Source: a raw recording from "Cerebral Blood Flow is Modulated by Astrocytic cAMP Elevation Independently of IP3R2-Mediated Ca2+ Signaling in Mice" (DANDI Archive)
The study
The authors ask whether a rise in cAMP in astrocytes, the cells that wrap the brain's blood vessels, changes vessel diameter, and whether this needs calcium release through the IP3 receptor type 2. bPAC, a bacterial enzyme that makes cAMP under blue light, was expressed in mouse cortical astrocytes by AAV. IP3R2 knockouts, startle and whisker stimulation serve as comparisons.

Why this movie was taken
It is one of many recordings, from the control group compared with bPAC mice: a male C57BL/6J mouse, 10 weeks old, awake, given blue light. Somatosensory cortex is seen from above with a one-photon macroscope. A red astrocytic calcium indicator brightens as calcium rises; vessels are dark and single cells are not resolved. Left: fluorescence, fixed contrast. Right: smoothed change from the first 14 s (mid-grey none, white brighter, black dimmer; ±31.5%). Blue light is on from 14.2 to 15.2 s; the even flash then is light leaking into the camera. The excerpt runs 0 to 89.4 s in 150 frames, about 0.6 s apart, each averaging three raw frames. Motion and bleaching are not corrected; blood volume, movement and bleaching also change brightness. Scale not recorded; the picture may be rotated or mirrored.

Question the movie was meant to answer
In a control mouse, does brightness over the cortex or its vessels change around the blue-light pulse, and if so when and where?

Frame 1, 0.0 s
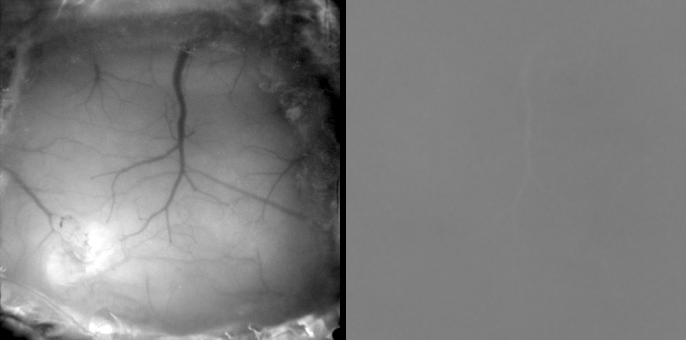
The cortex is at rest, with astrocytic calcium close to its average for the 14 s before the light. Through the window lie the pial vessels, dark because haemoglobin absorbs light, and beneath them cortex whose astrocytes carry the red calcium indicator. A thick trunk with tapering branches dominates, probably a vein draining toward the window edge, though flow direction is not visible. The intensely bright patch near a side vessel may be an injection site with strong expression or disturbed tissue; its brightness alone does not mean high calcium.

Astrocyte endfeet wrap vessels within the cortex. In other work, noradrenaline released during arousal drives astrocytic calcium release through IP3R2, while cAMP is a separate signal that bPAC can impose. This control mouse should lack that light-driven cAMP, so the pulse asks what light itself does, for instance by warming tissue or startling an awake animal.

The change map is nearly uniform, so no calcium wave or local event is under way. Only the trunk and its main branches show faintly brighter than baseline, which fits slightly less blood or a slightly narrower vessel now than on average over the baseline; a small brain shift could also contribute.

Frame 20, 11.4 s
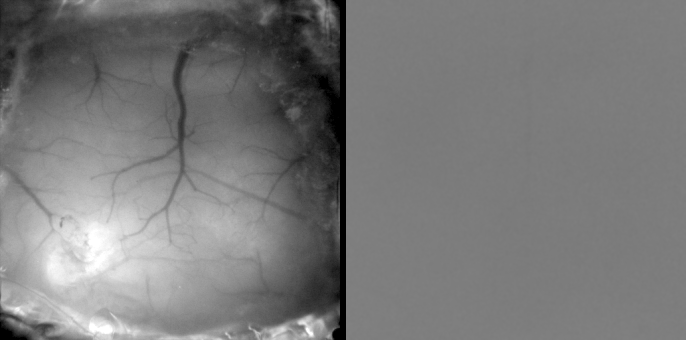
The cortex stays at rest, with no astrocytic calcium event before the light. The tissue hovers around its baseline average, drifting very slightly brighter near 9.6 s and slightly dimmer by 11.4 s. This small change affects the whole field at once, without an origin or spreading front, so it gives no sign of a calcium wave. Slow swings in blood volume or arousal could produce it, as could lamp fluctuation. Because these frames are part of the baseline, they must average near zero; the useful point is how little they vary around it.

The bright trace along the trunk had essentially gone by 1.8 s, which makes sustained narrowing unlikely and favours a brief movement, focus shift or blood-volume fluctuation. A barely darker trace along the trunk at 11.4 s hints at the opposite change, but it is too faint to call dilation. Any response to the pulse must exceed this quiet background.

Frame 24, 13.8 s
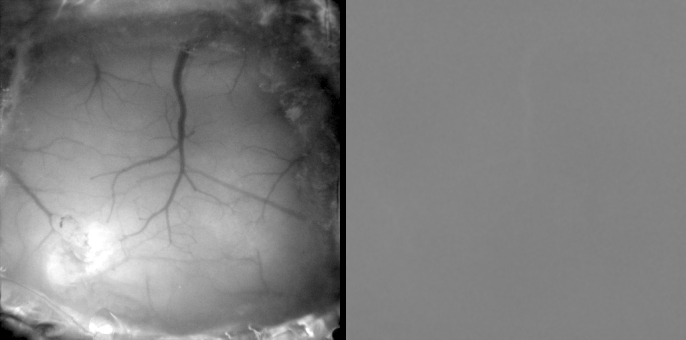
The cortex remains at rest just before the blue light, with no astrocytic calcium event. From about 12.6 s the whole field brightens very slightly, ending just above its baseline average at 13.8 s. The rise is shallow and nearly even, with no local origin or travelling front, so it looks like another slow swing in background brightness, probably from blood volume, arousal or the lamp. It starts before the pulse, so the light cannot have caused it.

The trunk now shows a faintly brighter trace, just detectable at 13.2 s, reversing the barely darker one at 11.4 s. Slightly less absorbing blood would do this, as in spontaneous vasomotion of an awake animal, but so would a tiny brain movement or focus shift, and the trunk shows no clear change in width. Brightness along this vessel therefore wavers both ways without stimulation, so a similarly faint trace after the pulse would not count as a response.

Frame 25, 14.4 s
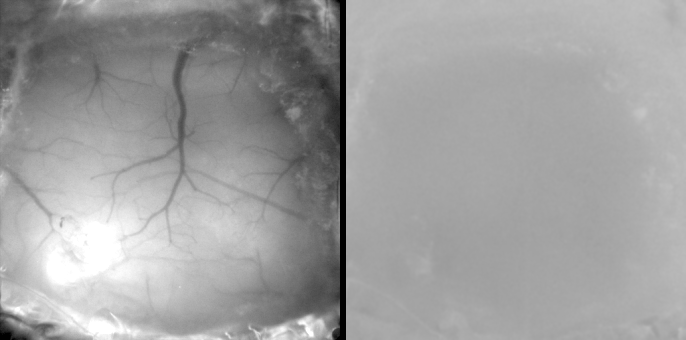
Blue light is now reaching the cortex, but the brightening is not a readable astrocytic calcium response. The whole field jumps within one frame, by roughly 10% over the cortex and somewhat more around the window rim, including a compact spot that was already bright before the pulse. Astrocytic calcium release in other work usually builds over seconds and would not favour the non-cortical rim. Light leaking into the camera, scattered most strongly by the rim, explains this pattern better; some blue-excited fluorescence could add to it.

The trunk and branches keep their width and position, and the faint pre-pulse trace along the trunk has almost merged with the surroundings. Haemoglobin absorbs blue light strongly, so vessels probably return less of the leak, and their brightness cannot report blood volume now. Without bPAC, no light-driven cAMP rise is expected; any warming or startle must be judged after the light goes off.

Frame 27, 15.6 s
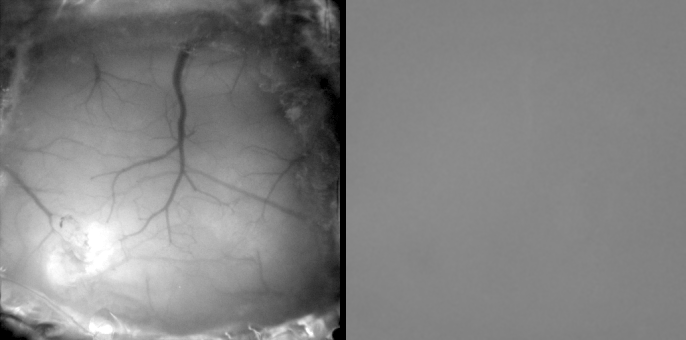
The cortex returns almost to its pre-pulse state once the blue light ends, with no clear astrocytic calcium response yet. The even brightening has partly faded by 15.0 s and is gone by 15.6 s, along with the extra brightness at the rim and its compact spot. Indicator reporting a real calcium rise would probably decay over seconds and would not fall everywhere at once with the lamp. This supports light leak, perhaps with some blue-excited fluorescence, and the intermediate 15.0 s level probably averages lit and unlit raw frames.

What remains is cortex about 2% above baseline, against nearly 1% at 13.8 s, with the window edges still near zero. That is only just beyond the largest swing before the pulse. It could be the first hint of a response, or the slow climb that was already under way before the light. The trunk again carries a barely brighter trace, resembling the one seen before the light, and its width does not visibly change. That gives no evidence of early constriction or dilation, and 0.4 s after the pulse is too soon to exclude slower effects of arousal or warming on astrocytes or vessels.

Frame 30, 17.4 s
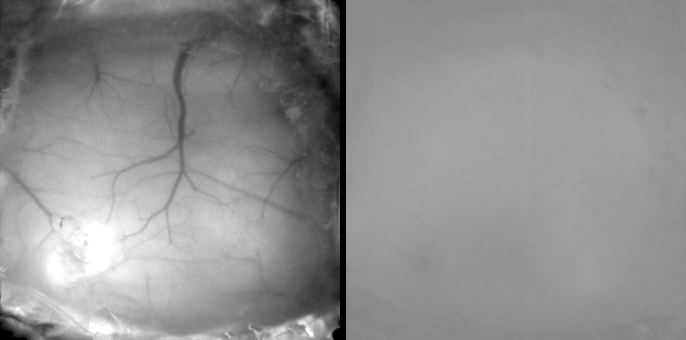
The cortex is beginning a slow, widespread brightening that probably includes a rise in astrocytic calcium. The tissue signal is about 2% above baseline at 15.6 s, passes every pre-pulse swing at 16.2 s with just over 3%, reaches 4% at 16.8 s and then climbs faster to about 7% by 17.4 s. Unlike the light leak, it builds after the lamp is off and favours cortex, strongest on both sides of the trunk, while the window edges and the compact rim spot rise less.

A startle or arousal response to the light would fit: in other awake mice, startle and locomotion raise noradrenaline and recruit astrocytes widely (PMC9352348). Spontaneous arousal does the same (PMC10089924), and this tissue was already brightening slightly before the pulse, so coincidence is a real alternative. No bPAC-made cAMP is needed. Arousal itself is not measured here, and lower blood volume could contribute.

The trunk's faint bright trace, clearest at 16.2 s, weakens against the brighter tissue by 17.4 s. Its width does not visibly change, so no vessel response is established.

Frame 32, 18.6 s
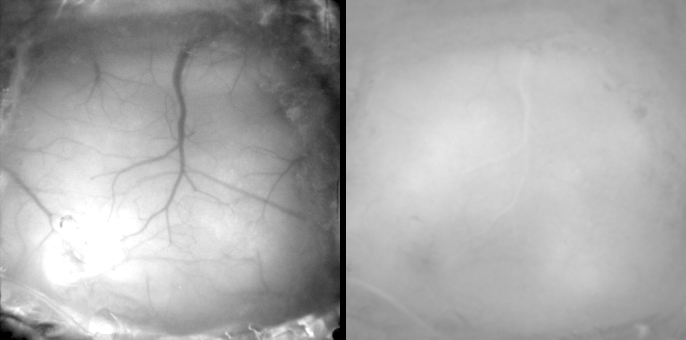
Astrocytes across the cortex are probably now in a strong, shared calcium rise. The brightening accelerates from about 7% at 17.4 s to some 17-24% over most of the cortex by 18.6 s, over three seconds after the lamp went off. Tissue on both sides of the trunk rises together, with no resolved travelling front, and the window edges rise less. A brain-wide signal such as arousal-evoked noradrenaline would fit better than cell-to-cell spread, and lower blood volume alone is an unlikely cause of so large a rise.

The intensely bright patch changes less in proportion, perhaps because its tissue is damaged or its fixed fluorescence is high, so strong expression does not equal strong response.

A bright trace reappears along the trunk and two branches, as the trunk loses about a tenth of its contrast with the tissue. The brain also shifts very slightly, by about a fiftieth of the trunk's width, as a body movement might do, but that would give paired light and dark edges rather than a lightened vessel. Less haemoglobin in the trunk is therefore more likely. In other awake mice, large draining veins lose haemoglobin at the start of locomotion (PMC11931294). The trunk's width shows no clear change, so constriction is not shown.

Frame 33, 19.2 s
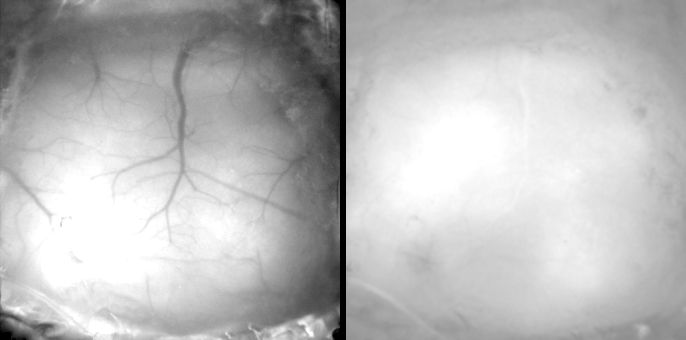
Astrocytes across the cortex are still in a shared, probable calcium rise, and it remains steep. Within 0.6 s the signal climbs to about 25-30% above baseline over much of the cortex. A broad territory beside the trunk, on the bright patch's side, passes the map's +31.5% ceiling, so its true size is now hidden. It was already the strongest at 18.6 s; across the trunk the rise is more even, at about 25-28%, and tissue around the lower branches reaches only about 20%. The pattern therefore grows in place, which fits a common drive such as arousal-related noradrenaline better than calcium spreading from one focus. Local differences may reflect astrocyte responsiveness or indicator expression.

The intensely bright patch still changes least among the cortical regions, but it does rise, to nearly 18%. Damage or fixed fluorescence could explain the smaller change.

The light traces along the trunk and branches persist and are only slightly weaker than at 18.6 s, while the brighter tissue makes them harder to see. The trunk's width does not visibly change, so neither constriction nor dilation is established.

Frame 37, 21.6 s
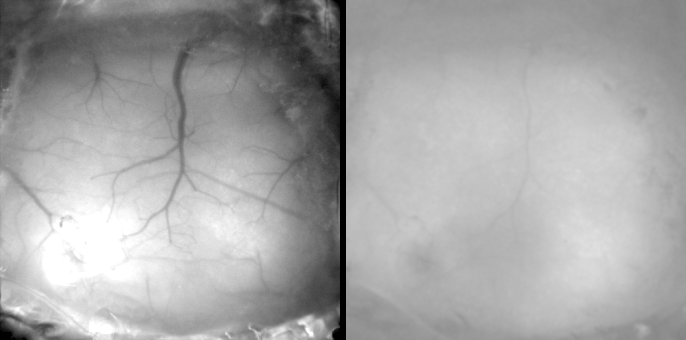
Astrocytes across the cortex reach the peak of their probable shared calcium rise at about 19.8 s, some 4.6 s after the blue light ended, and then begin to recover. The territory beside the trunk exceeds the map's ceiling at the peak, and tissue across the trunk comes to about 30%. By 21.6 s the signal has fallen to roughly 12-22% above baseline, so calcium is probably being cleared from the cytosol as the drive fades. The territory that peaked most strongly falls fastest, leaving the one across the trunk, farther from its root, the brightest. Astrocytes therefore recover at regionally different rates, without a travelling front.

The side vessel near the bright patch turns darker than its surroundings from 19.8 s and the trunk with its lower branches from about 21.0 s, reversing the light trace seen during the rise. More blood or slight dilation would fit: in other awake mice, draining veins first lose haemoglobin at the start of locomotion and then gain it above baseline (PMC11931294). Added absorption could hasten the signal's fall. The brain stays almost still during this reversal, so movement is a weaker explanation, but the trunk's width does not clearly change and dilation is not shown.

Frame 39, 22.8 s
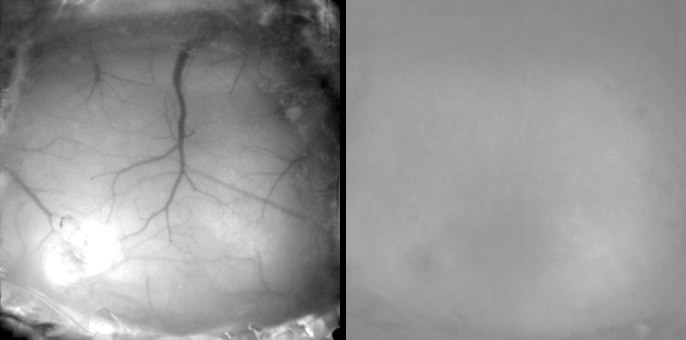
Astrocytes across the cortex continue to recover from the probable shared calcium rise, with calcium likely being pumped back into stores and out of the cells. Between 21.6 and 22.8 s the signal drops from about 16% to 9% above baseline on average. The territory across the trunk, farther from its root, still lags at about 13-15%, while tissue around the trunk's lower branches is already lower, near 7%. These areas dim in place, without a moving front, so they differ in recovery, in the size of their rise or in local blood absorption. Returning blood could be adding to the fall, but its share cannot be separated here.

The dark trace along the trunk and branches fades through 22.2 s and is nearly gone at 22.8 s, leaving at most a faint lighter line on the upper trunk. Trunk width does not visibly change. This argues against sustained dilation of these surface vessels and fits a brief blood-volume change; dilation within the cortex cannot be judged.

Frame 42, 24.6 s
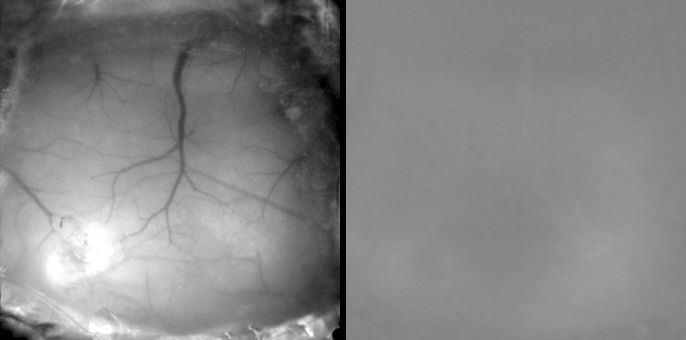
Astrocytes across most of the cortex have nearly returned to resting calcium, about 9 s after the blue light ended. The signal falls steadily from about 8-10% above baseline at 22.8 s to just a few percent at 24.6 s, with no second rise. Tissue around the trunk's lower branches is already close to baseline, while the territory across the trunk, farther from its root, keeps a weak, finely mottled excess of perhaps 5%. Because this residue shrinks in place, it probably reflects slower calcium clearance or local differences in drive or expression, not spread to new tissue. A brief shared drive that has ended, such as startle-evoked noradrenaline, would fit, though extra blood absorption may still be lowering the signal.

The upper trunk regains a faint lighter trace, clearest at 24.6 s, but it is no stronger than those before the pulse and the trunk's width does not visibly change. It could be slightly less blood or a small movement, so it does not establish constriction.

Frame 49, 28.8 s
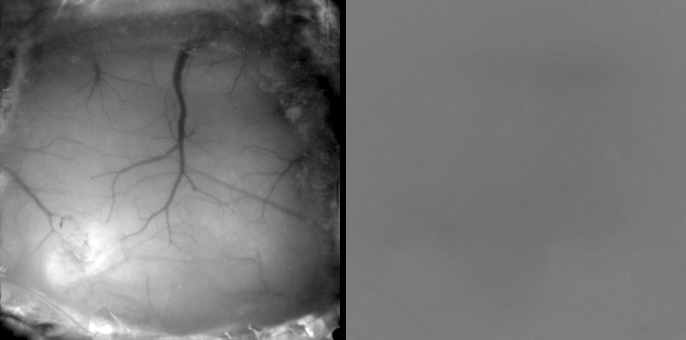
Astrocytes across the cortex have finished their probable shared calcium rise, and the signal now dips just below its pre-pulse average. The few-percent excess at 24.6 s shrinks slowly, pauses with a very slight uptick at 26.4 s, reaches about baseline at 27.6 s and lies perhaps 2-3% below it by 28.8 s. The mottled residue across the trunk, farther from its root, fades in place over the same period, as expected if its astrocytes simply clear calcium later.

The undershoot covers most of the field, slightly deeper beside the trunk near its root, and has no moving front. Greater blood volume within the cortex, bleaching or calcium settling below its earlier average could each cause it, and the movie cannot separate them.

The trunk's lighter trace strengthens briefly at 26.4 s, extending into the branches, then nearly vanishes by 28.8 s without a clear change in width. So brief a trace fits a small movement or blood-volume fluctuation better than sustained constriction.

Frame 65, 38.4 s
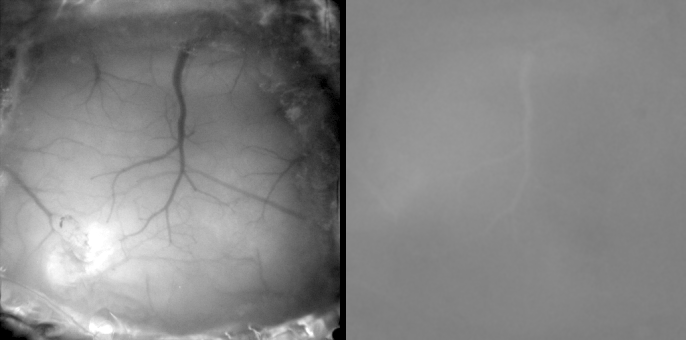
Astrocytes across the cortex stay quiet until about 36.6 s, when a second, weaker brightening starts that may be a new calcium rise. The undershoot deepens to about 4% by 31.2-31.8 s, then eases to about 2% below baseline. Such partial recovery without stimulation fits slowly shifting blood volume or resting calcium better than bleaching alone. Between 36.6 and 38.4 s the whole field climbs. Cortex on the bright patch's side of the trunk gains about 7 percentage points and reaches 5% above baseline, strongest near the side vessel there. The opposite side starts lower and gains about 4 points, so it only reaches baseline although it takes part.

This comes some 21 s after the blue light ended, so a spontaneous event, such as a fresh bout of arousal, is more likely than a delayed light response. Less blood within the cortex could also brighten it.

The trunk, its branches and the side vessel lighten sharply at 37.2-37.8 s, when the tissue has only begun to rise, and the trunk loses about an eighth of its contrast. An early fall in venous blood would fit, as reported in draining veins at the start of locomotion (PMC11931294). The brain hardly shifts, so sideways movement is unlikely, but the trunk's width does not visibly change and constriction is not shown.

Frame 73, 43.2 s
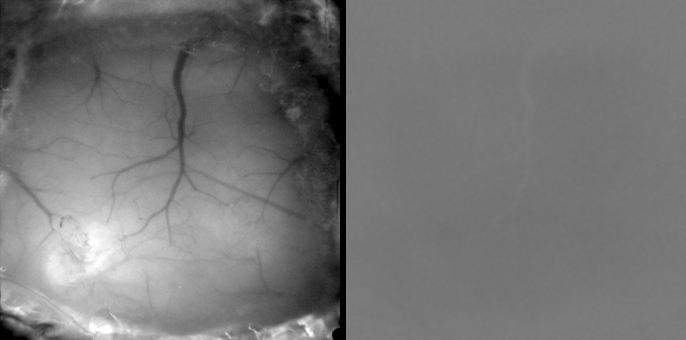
Astrocytes across the cortex complete a second, weaker brightening, probably a small calcium rise that is already over. It peaks at 39.0-39.6 s, at about 8% above baseline around the side vessel next to the bright patch and about 3% across the trunk. Measured from the preceding low, that is a gain of roughly 10 points on the patch's side and 7 across the trunk, so the event is shared but uneven. It fades in place to about baseline by 41.4 s, and by 43.2 s most of the field lies some 2-3% below baseline. It lasts about as long as the first event at half height, near 3 s. A weak spontaneous arousal is plausible, but with so small a change a swing in blood volume could produce part of it.

The trunk's lighter trace weakens by 40.2 s and has almost vanished at 40.8 s, while the side vessel turns barely darker; the trunk lightens faintly again by 42.6 s. This loosely repeats the first event's order, as would blood content falling and then refilling. The trunk's width does not visibly change, so neither constriction nor dilation is established.

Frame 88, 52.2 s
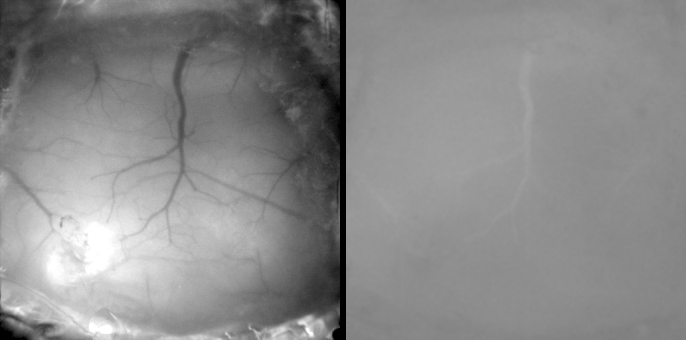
Astrocytes across the cortex have probably begun a third shared brightening after several quiet seconds. The field sinks to about 4% below baseline at 46.2 s, lifts at 48.0 s without a sustained rise and dips again. Between 50.4 and 52.2 s it climbs to about 7% above baseline on the bright patch's side of the trunk and 3-4% across it, a gain of nearly 10 and 7 points. The rise is widespread with no travelling front. At some 35 s after the blue light ended it is more likely a spontaneous arousal-related calcium rise than a delayed response.

The trunk, its branches and the side vessel near the patch lighten more than the surrounding tissue, as in the earlier rises. The trunk's trace is plain by 51.0 s, while the tissue is still below baseline, and at 52.2 s about a sixth of its contrast is lost. Reduced blood content or slight narrowing would fit, and less absorption could also lift the tissue signal. The brain stays almost still and the trace follows the vessel's own outline, so sideways movement is an unlikely cause. Trunk width does not visibly change, so constriction remains unproven.

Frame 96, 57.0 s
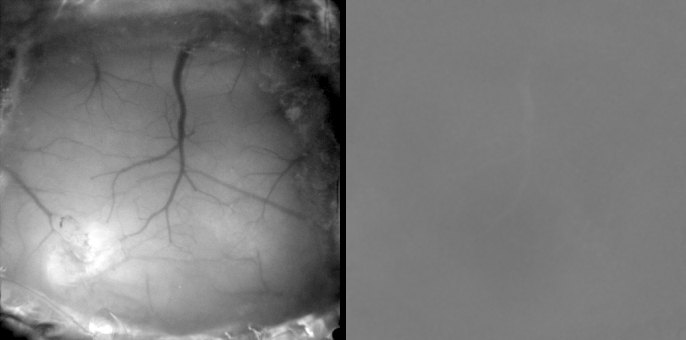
Astrocytes across the cortex complete a third brightening, probably another small, shared calcium rise. It peaks at 53.4 s at about 11% above baseline in the territory between trunk and side vessel and 6% across the trunk, then fades in place to about baseline by 56.4 s and just below it at 57.0 s. Tissue around the trunk's lower branches reaches baseline first, as after the first event, so regional differences in calcium clearance, response size or blood absorption seem to recur. From its preceding low the field gains about 10 points, more than in the second event but well under half of the first. Its timing, long after the light, still favours spontaneous arousal, although blood volume could contribute.

The trunk's lighter trace weakens at the tissue peak and is almost gone by 55.2 s, while the side vessel turns barely darker around 53.4-55.2 s. The trunk lightens faintly again by 57.0 s. Blood emptying and refilling would fit; without a visible width change, neither constriction nor dilation is established.

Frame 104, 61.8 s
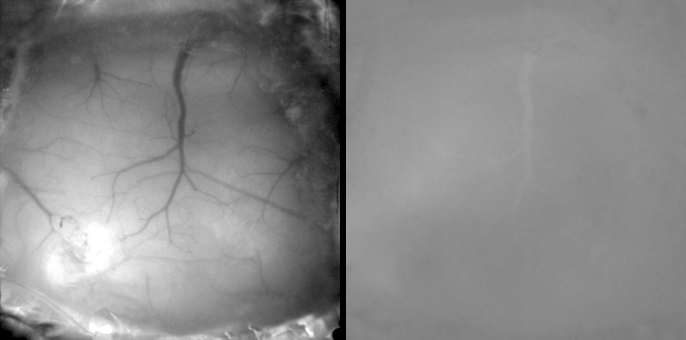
Astrocytes across the cortex have probably begun a fourth calcium rise after a few quiet seconds. The field sinks to about 3% below baseline around 58.8-59.4 s and is barely recovering at 60.0 s. It then climbs to a few percent above baseline at 61.2 s and about 7% by 61.8 s in the strongest territory, between trunk and side vessel on the bright patch's side. The third event favoured this same territory, so its astrocytes may be more responsive or receive more drive; tissue around the trunk's lower branches starts at the same time but rises less. Repeated rises this long after the light favour spontaneous arousal, without establishing it.

The trunk, its branches and the side vessel are already faintly lighter at 57.6-60.0 s, while tissue is still below baseline, and stand out most at 61.2 s, when the trunk has lost about a sixth of its contrast. Falling blood content could therefore lead the tissue rise and add to it. The brain shifts too little to make the trace by sideways movement, but unchanged trunk width leaves constriction unproven.

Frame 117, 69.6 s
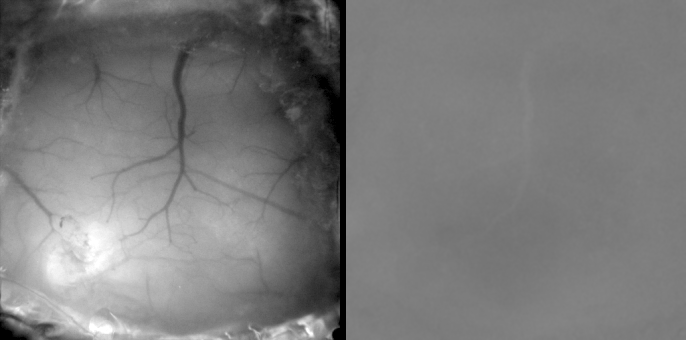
Astrocytes complete the fourth brightening and follow it at once with a fifth, probably two small calcium rises that partly merge. In the territory between trunk and side vessel the fourth peaks at 62.4 s at about 8% above baseline and sinks to about 3.5% by 64.8 s without reaching rest. The fifth then peaks at 66.6 s at about 10%, higher than the fourth, and tissue across the trunk rises with it to about 5%. A renewed bout of arousal would fit. Between 67.2 and 68.4 s the field drops from about 5% to baseline as calcium is probably cleared, perhaps with added absorption by returning blood. Tissue around the trunk's lower branches again goes lowest, a few percent below baseline.

The side vessel is barely darker at 62.4-64.8 s and again around 67.8-68.4 s, consistent with refilling. The trunk's light trace has thinned by 64.8 s, strengthens again at 65.4-66.0 s as the fifth rise begins, weakens during the fall and returns by 69.6 s. Changing blood content could explain this; width does not visibly change.

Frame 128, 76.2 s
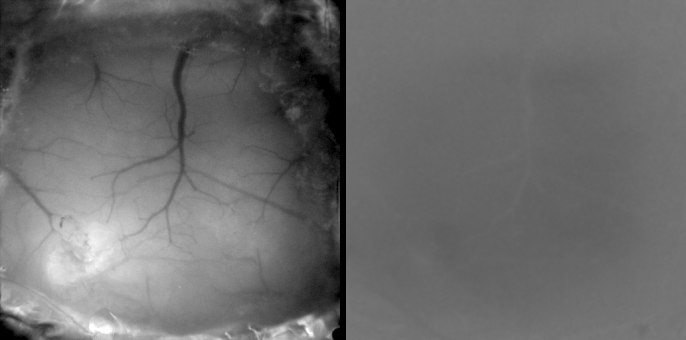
Astrocytes across the cortex stay quiet after the fifth brightening, with no new calcium rise, while the signal sinks to its lowest level so far. Most of the field lies near baseline or slightly below it at 69.6 s, drops to about 3% below by 70.8 s, holds nearly level from 72.0 to 73.8 s, then reaches perhaps 5-7% below by 76.2 s. Cortex on both sides of the trunk dims more than the window edges, without a moving front. Astrocytic calcium settling lower after repeated rises, or more blood within the cortex, could cause this. Bleaching probably contributes to the long-term decline but would not readily explain these uneven steps.

The trunk and branches look lighter than the tissue, most clearly around 72.0-73.2 s, and the side vessel is faintly traced too. Now that the tissue is dimming, vessels that simply dim less would look lighter, so the trace need not mean less blood. Trunk width does not visibly change.

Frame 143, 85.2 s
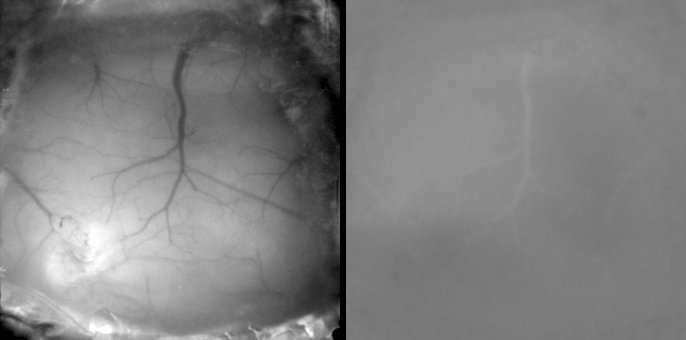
Astrocytes on the bright patch's side of the trunk have probably begun a sixth calcium rise after a long quiet spell. The field stays about 7% below baseline, lowest around 79.2-81.0 s, and barely lifts by 82.2 s. It then recovers to perhaps 3% below at 84.0 s and by 85.2 s reaches about 4% above in the familiar territory between trunk and side vessel, a gain of some 11 points from its low. Tissue across the trunk and around its lower branches gains about 7 points and is still slightly below baseline. The quick rebound shows that bleaching alone did not cause the low. Some 70 s after the pulse, spontaneous arousal remains the likelier drive. The territory's border near the patch is gradual, so it probably reflects a regional difference in drive, astrocyte response or blood absorption.

The trunk, faintly traced until 82.2 s, lightens clearly at 84.0 s while tissue is still below baseline, then rises above its own baseline with its branches and the side vessel. Falling blood content may again lead the tissue signal. The brain hardly shifts, so sideways movement is unlikely, but trunk width does not visibly change.

